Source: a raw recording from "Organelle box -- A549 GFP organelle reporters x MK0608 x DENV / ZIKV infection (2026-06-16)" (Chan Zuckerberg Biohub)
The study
Live A549 human lung adenocarcinoma cells, each well with one GFP organelle marker and one mCherry virus reporter, were filmed in 3D on a spinning-disk confocal, uninfected or infected with dengue or Zika virus, with the replication inhibitor MK-0608 or its solvent DMSO.

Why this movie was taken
It is one of 16 fields of Zika-infected, DMSO-treated cells (well C4) with this marker; the others are Zika with 30 µM MK-0608 and uninfected cells with either treatment. Fields of a well may overlap. Top left: GFP-SEC61B (endoplasmic reticulum). Top right: label-free phase, one plane. Bottom left: mCherry pAL17, a ZIKV translocation sensor; from general knowledge, not the record, such sensors are anchored in the ER and enter the nucleus once cut by the viral protease. Bottom right: merge, GFP green, mCherry magenta. Four frames, 0, 6, 12 and 18 h after the first; filming began a few hours after virus was added, dose not given. 0.353 µm per pixel. GFP is a maximum projection that may not span the whole cell depth. Gamma 0.7, fixed contrast; bright parts can saturate. No bleaching, drift or focus correction. Cells may move, divide or detach unseen between frames.

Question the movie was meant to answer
Do the distribution of the ER marker, the location of the Zika sensor and the state of the cells change over 18 h in virus-exposed cells without the antiviral, and if so when and in which cells?

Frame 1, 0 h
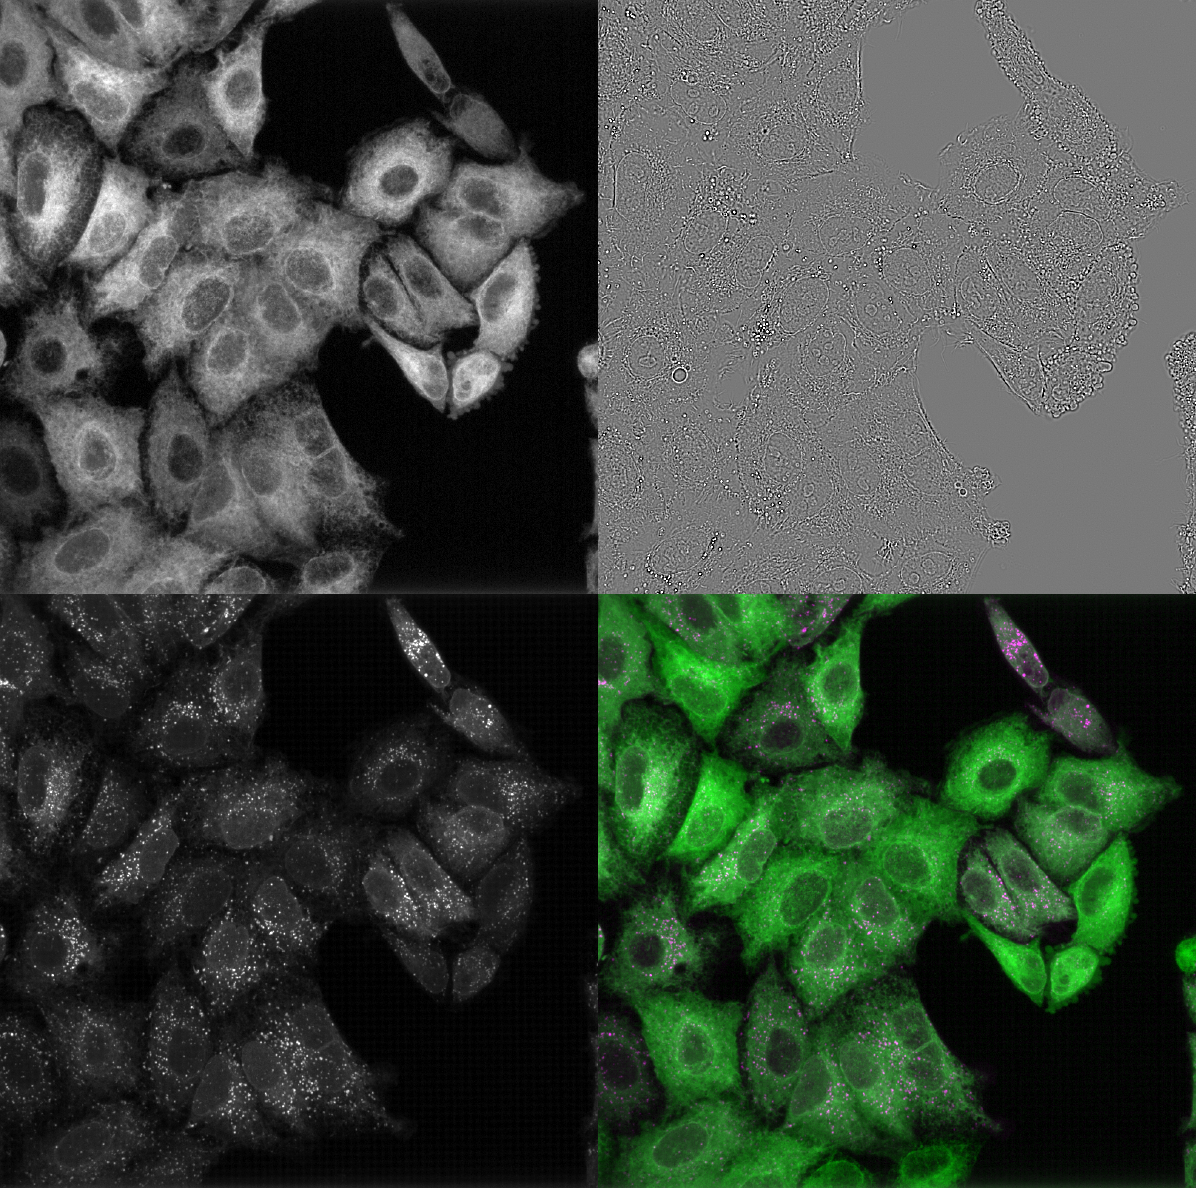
These A549 cells carry SEC61B, a subunit of the ER translocon, so its GFP tag traces the membrane where secretory and membrane proteins are made. Zika virus depends on that same membrane: in other work, its RNA is translated there into a polyprotein, which the NS2B-NS3 protease helps to cut, and replication compartments form as pockets in the ER, often gathering beside the nucleus. The ER-anchored sensor should release mCherry into the nucleus once the protease cuts it. With only DMSO present, replication is free to proceed, and the movie asks which cells show it.

At this point the ER looks largely normal. SEC61B outlines nuclear envelopes and fills the cytoplasm as a continuous network thinning toward the cell edges, with no compact perinuclear mass. A few cells hold broadly denser ER on one side of the nucleus, as uninfected cells of this experiment also do. Its level varies widely between neighbours, probably reflecting reporter expression and cell thickness. Most of the sensor is a diffuse haze that also marks some nuclear rims, as an ER-anchored protein would; bright puncta stand out from it but hold only about a fifth of the signal, possibly lysosomes holding acid-resistant mCherry or sensor aggregates. The faint diffuse signal in nuclei is no stronger than in uninfected cells, so protease activity is not evident; early infection remains possible. Most cells are flat and attached. Bleb-like beads line some free margins. Two slender cells at the island's edge combine weak SEC61B with strong sensor signal, probably because the two reporters are expressed independently.

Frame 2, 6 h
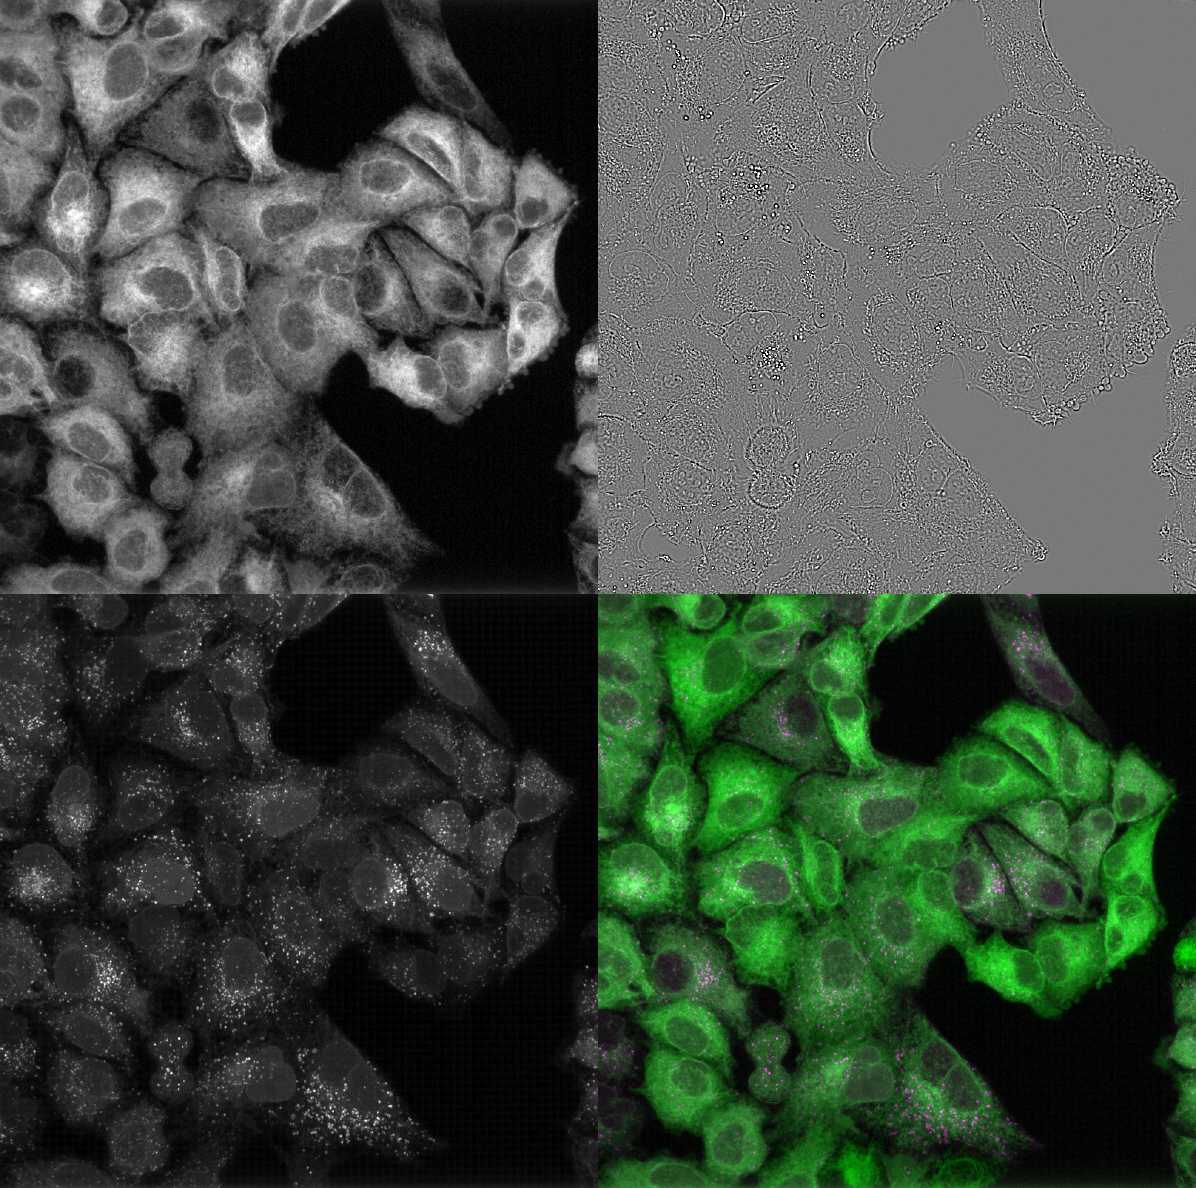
Some cells may be starting to draw ER together beside the nucleus, while at least one cell remains healthy enough to divide. In a minority, including two at the left and one next to the binucleate cell at the lower margin, SEC61B forms a dense patch on one side of the nucleus. The change is modest: a cell at the left, probably the same one as at 0 h, already had broadly one-sided ER, which has tightened from about 2.4 to 3.1 times the cell's typical level, against about 2.3 to 2.7 in one-sided uninfected cells. Zika-driven clustering of replication membranes could produce this, but so could cells becoming thicker as they crowd or round up. The sensor keeps its diffuse haze and puncta. A few nuclei, some in cells with the ER patches, look slightly brighter, but they stay within or close to the range of uninfected cells, so protease cleavage is not yet established.

One rounded pair is in cytokinesis, its ER split between two lobes joined by a narrow waist. The right-hand island holds more, smaller cells, probably through division and migration. A spread, elongated cell now occupies the site of the slender pair, and may be one of them after spreading.

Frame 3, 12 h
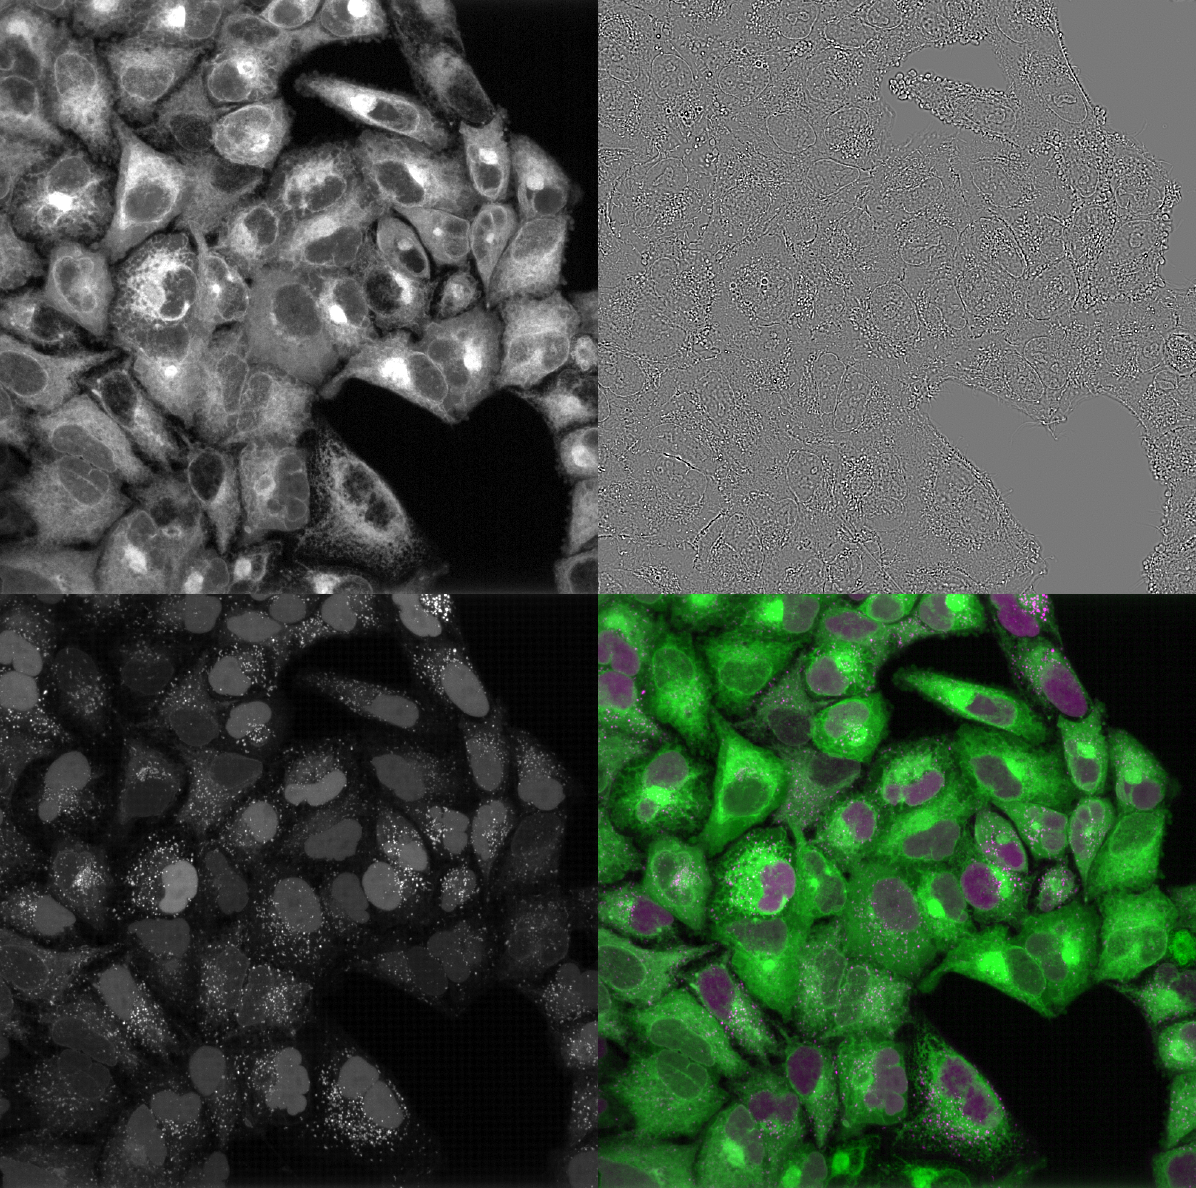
Sensor cleavage has become evident in many cells, and the ER is being reorganised alongside it. Diffuse mCherry fills about half the nuclei to more than three times their surroundings, while the cytoplasmic haze thins, as expected if viral protease cuts the sensor from its ER anchor; puncta persist. Uninfected cells show no such shift, which supports infection as the cause. Over the same six hours SEC61B has condensed into compact masses beside many nuclei, several of which are dented or kidney-shaped against them. Flat, spread cells show these masses too, so thickness alone no longer explains them; clustered replication membranes probably do. In other work Zika gathers ER into such masses beside bean-shaped nuclei (PMC8699624), although A549 nuclei can also be lobed without infection.

The two changes are not in lockstep. Some cells have a bright ER mass but only modest nuclear sensor, while the binucleate cell at the lower margin has both nuclei filled and coarse ER strands without a compact mass. Uneven reporter levels and infection timing could explain this. More than a quarter of the nuclei remain little brighter than their surroundings, and several of those cells keep reticular ER.

One left-central cell has ER riddled with round, SEC61B-free holes and one of the most strongly filled nuclei, resembling the ER-derived vacuolation reported in other Zika-infected cells (PMC6971992). Most cells remain attached, with no widespread death.

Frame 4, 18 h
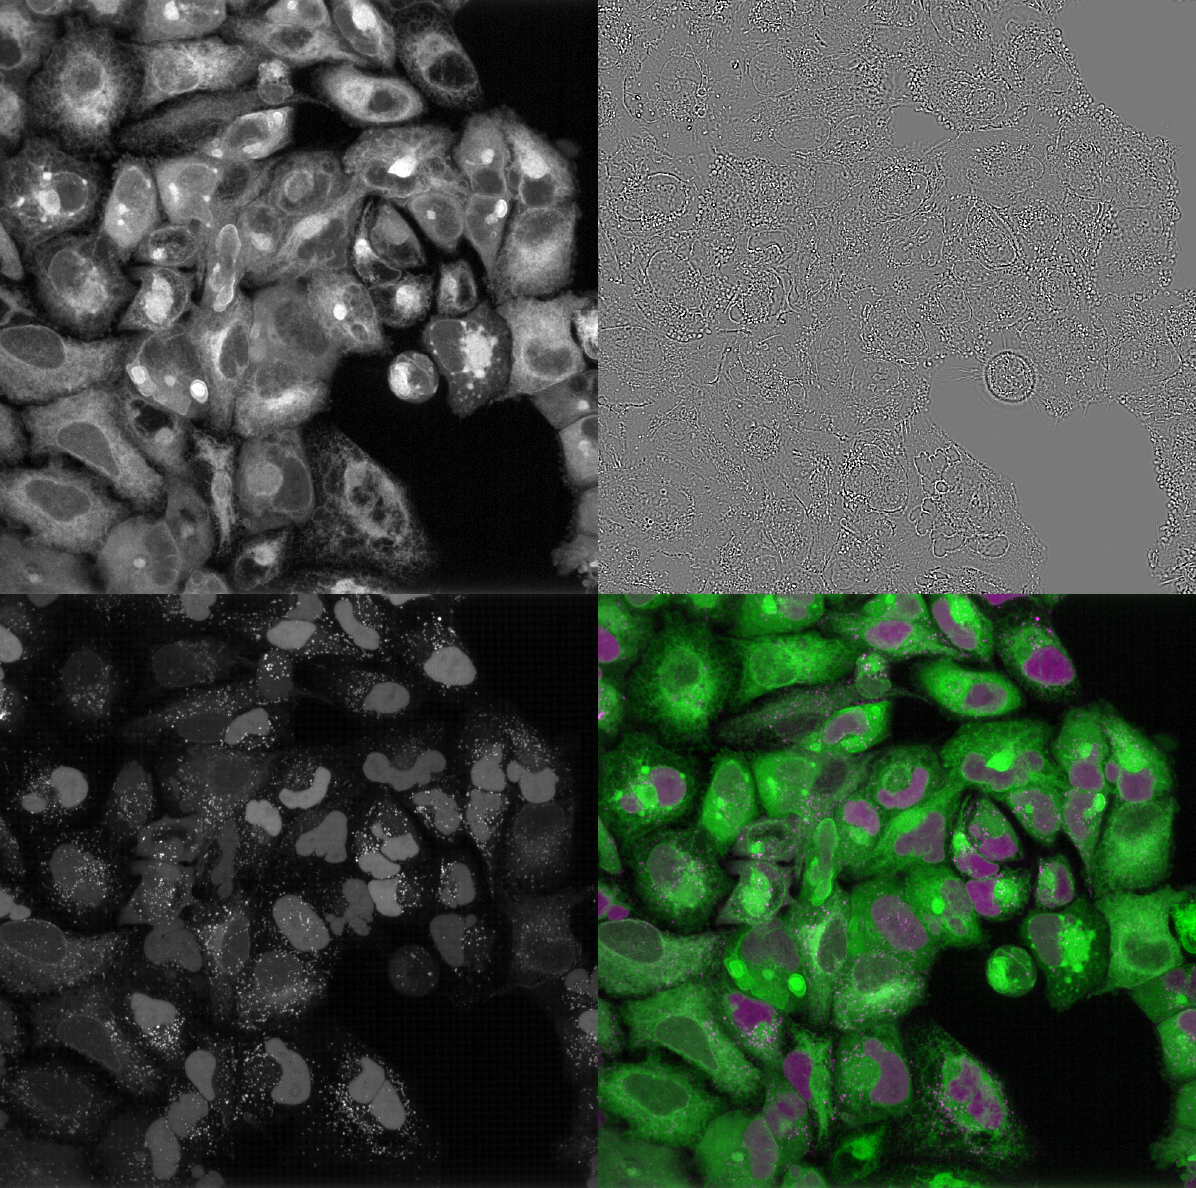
The sensor response has spread further, and the condensed ER has rounded up inside many cells. About 70% of nuclei now hold mCherry at more than three times their surroundings, up from about half, and the cytoplasmic haze has thinned again, consistent with continuing protease cleavage. SEC61B masses are often smooth, round bodies, but dense ER covers about the same share of the cells as at 12 h, so it has been reshaped more than enlarged. Nuclei bend around some of these bodies: one upper-central nucleus, kidney-shaped at 12 h, is a crescent, and a nearby oval one is now lobed around a bright mass. The ER bodies may push on the nuclei, or the cytoskeleton may shape both. Several cells at the left still have dim nuclei and reticular ER, so response remains uneven.

A few cells now look damaged. At the margin where two cells had dense ER masses, one cell carries clumped, beaded ER and another has rounded up; the rounded cell keeps a compact ER mass and its sensor is dim and spread through the whole cell, which suits dying better than dividing without proving it. Where the vacuolated cell lay, two shrunken, sharply outlined cells have sensor spread evenly through nucleus and cytoplasm, perhaps because the nuclear barrier has failed. One may be the vacuolated cell, but its identity is lost. The binucleate cell below keeps both nuclei filled, while its ER has opened into coarser strands and phase shows large curved outlines, possibly vacuoles, that were not there at 12 h. Most cells remain attached, so ER and nuclear changes precede any widespread cell loss.

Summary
Zika virus builds its replication machinery on the ER, the membrane that SEC61B marks. The sensor should release mCherry into the nucleus once viral protease cuts it. At 0 h the ER was a continuous network around mostly smooth nuclei, and the sensor was a diffuse cytoplasmic haze with bright puncta. By 6 h a minority of cells had slightly tighter ER beside the nucleus, close to what uninfected cells show, and one cell was completing division. Between 6 and 12 h the population changed markedly: mCherry filled about half the nuclei while the cytoplasmic haze thinned, and SEC61B condensed into juxtanuclear masses, often against dented nuclei. One cell's ER became riddled with holes. By 18 h about 70% of nuclei were filled, many ER masses were smooth globules, and several nuclei were crescents or lobed. One marginal cell had clumped ER, another had rounded up, and two shrunken cells had sensor spread through the whole cell. Some cells kept dim nuclei and reticular ER. Most cells stayed attached, so infection probably remodels the cell well before killing it.

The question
Largely answered. Both markers change. Nuclear sensor is not evident at 0 h, is not distinguishable from uninfected cells at 6 h, and is clear in many cells at 12 h and more at 18 h. ER gathering is doubtful at 6 h, common at 12 h, and often globular by 18 h. Many but not all cells respond, and the two changes do not always coincide. Cell state changes less: nuclei deform and a few cells vacuolate, shrink or round up, without widespread loss. The comparison wells support replication as the cause. One uninfected field with DMSO and one with MK-0608 showed no comparable wave of nuclear filling or ER condensation over 18 h. In two MK-0608-treated Zika fields both changes were limited at 12 h and clear in many cells by 18 h, so the inhibitor appears to delay and weaken them rather than abolish them. A second field of this well behaved like this one. These are a few fields from single wells, and six-hour gaps prevent reliable tracking and ordering of events within most cells.

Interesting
First, nuclei bend around ER masses (12 and 18 h). In other cells, Zika's compacted ER lies beside bean-shaped nuclei with microtubules at its core (PMC8699624), yet movement of its ER clusters was reported to be independent of microtubules and actin (PMC10754076). Membrane may push on the nuclei, or the cytoskeleton may shape both. Uninfected A549 nuclei here are sometimes lobed too, so only the close fit around an ER mass is suggestive. Frequent 3D imaging with lamin, microtubule and vimentin markers, plus cytoskeletal drugs, would test this.

Second, ER may follow two routes: compact masses in many cells, but coarse, opened strands in the binucleate cell at the lower margin, which is probably the same cell from 6 to 18 h and has filled nuclei from 12 h. Large curved outlines appear in phase only at 18 h, after the ER had coarsened. This could reflect vacuolation, or the sparser ER network reported in infected cells (PMC10754076). Confidence is low, given one main example. Correlative electron microscopy and a luminal ER marker would distinguish vacuoles from sparse ER.

Third, some cells have bright ER masses but weak nuclear sensor, notably at the right island's lower margin at 12 h. Sensor expression may be low, or cleavage may lag. SEC61B overexpression alone is a weaker explanation, because the uninfected fields with the same marker did not develop widespread masses. I am fairly sure of the mismatch, not its cause. Staining for dsRNA and NS3 in the same cells would separate these.

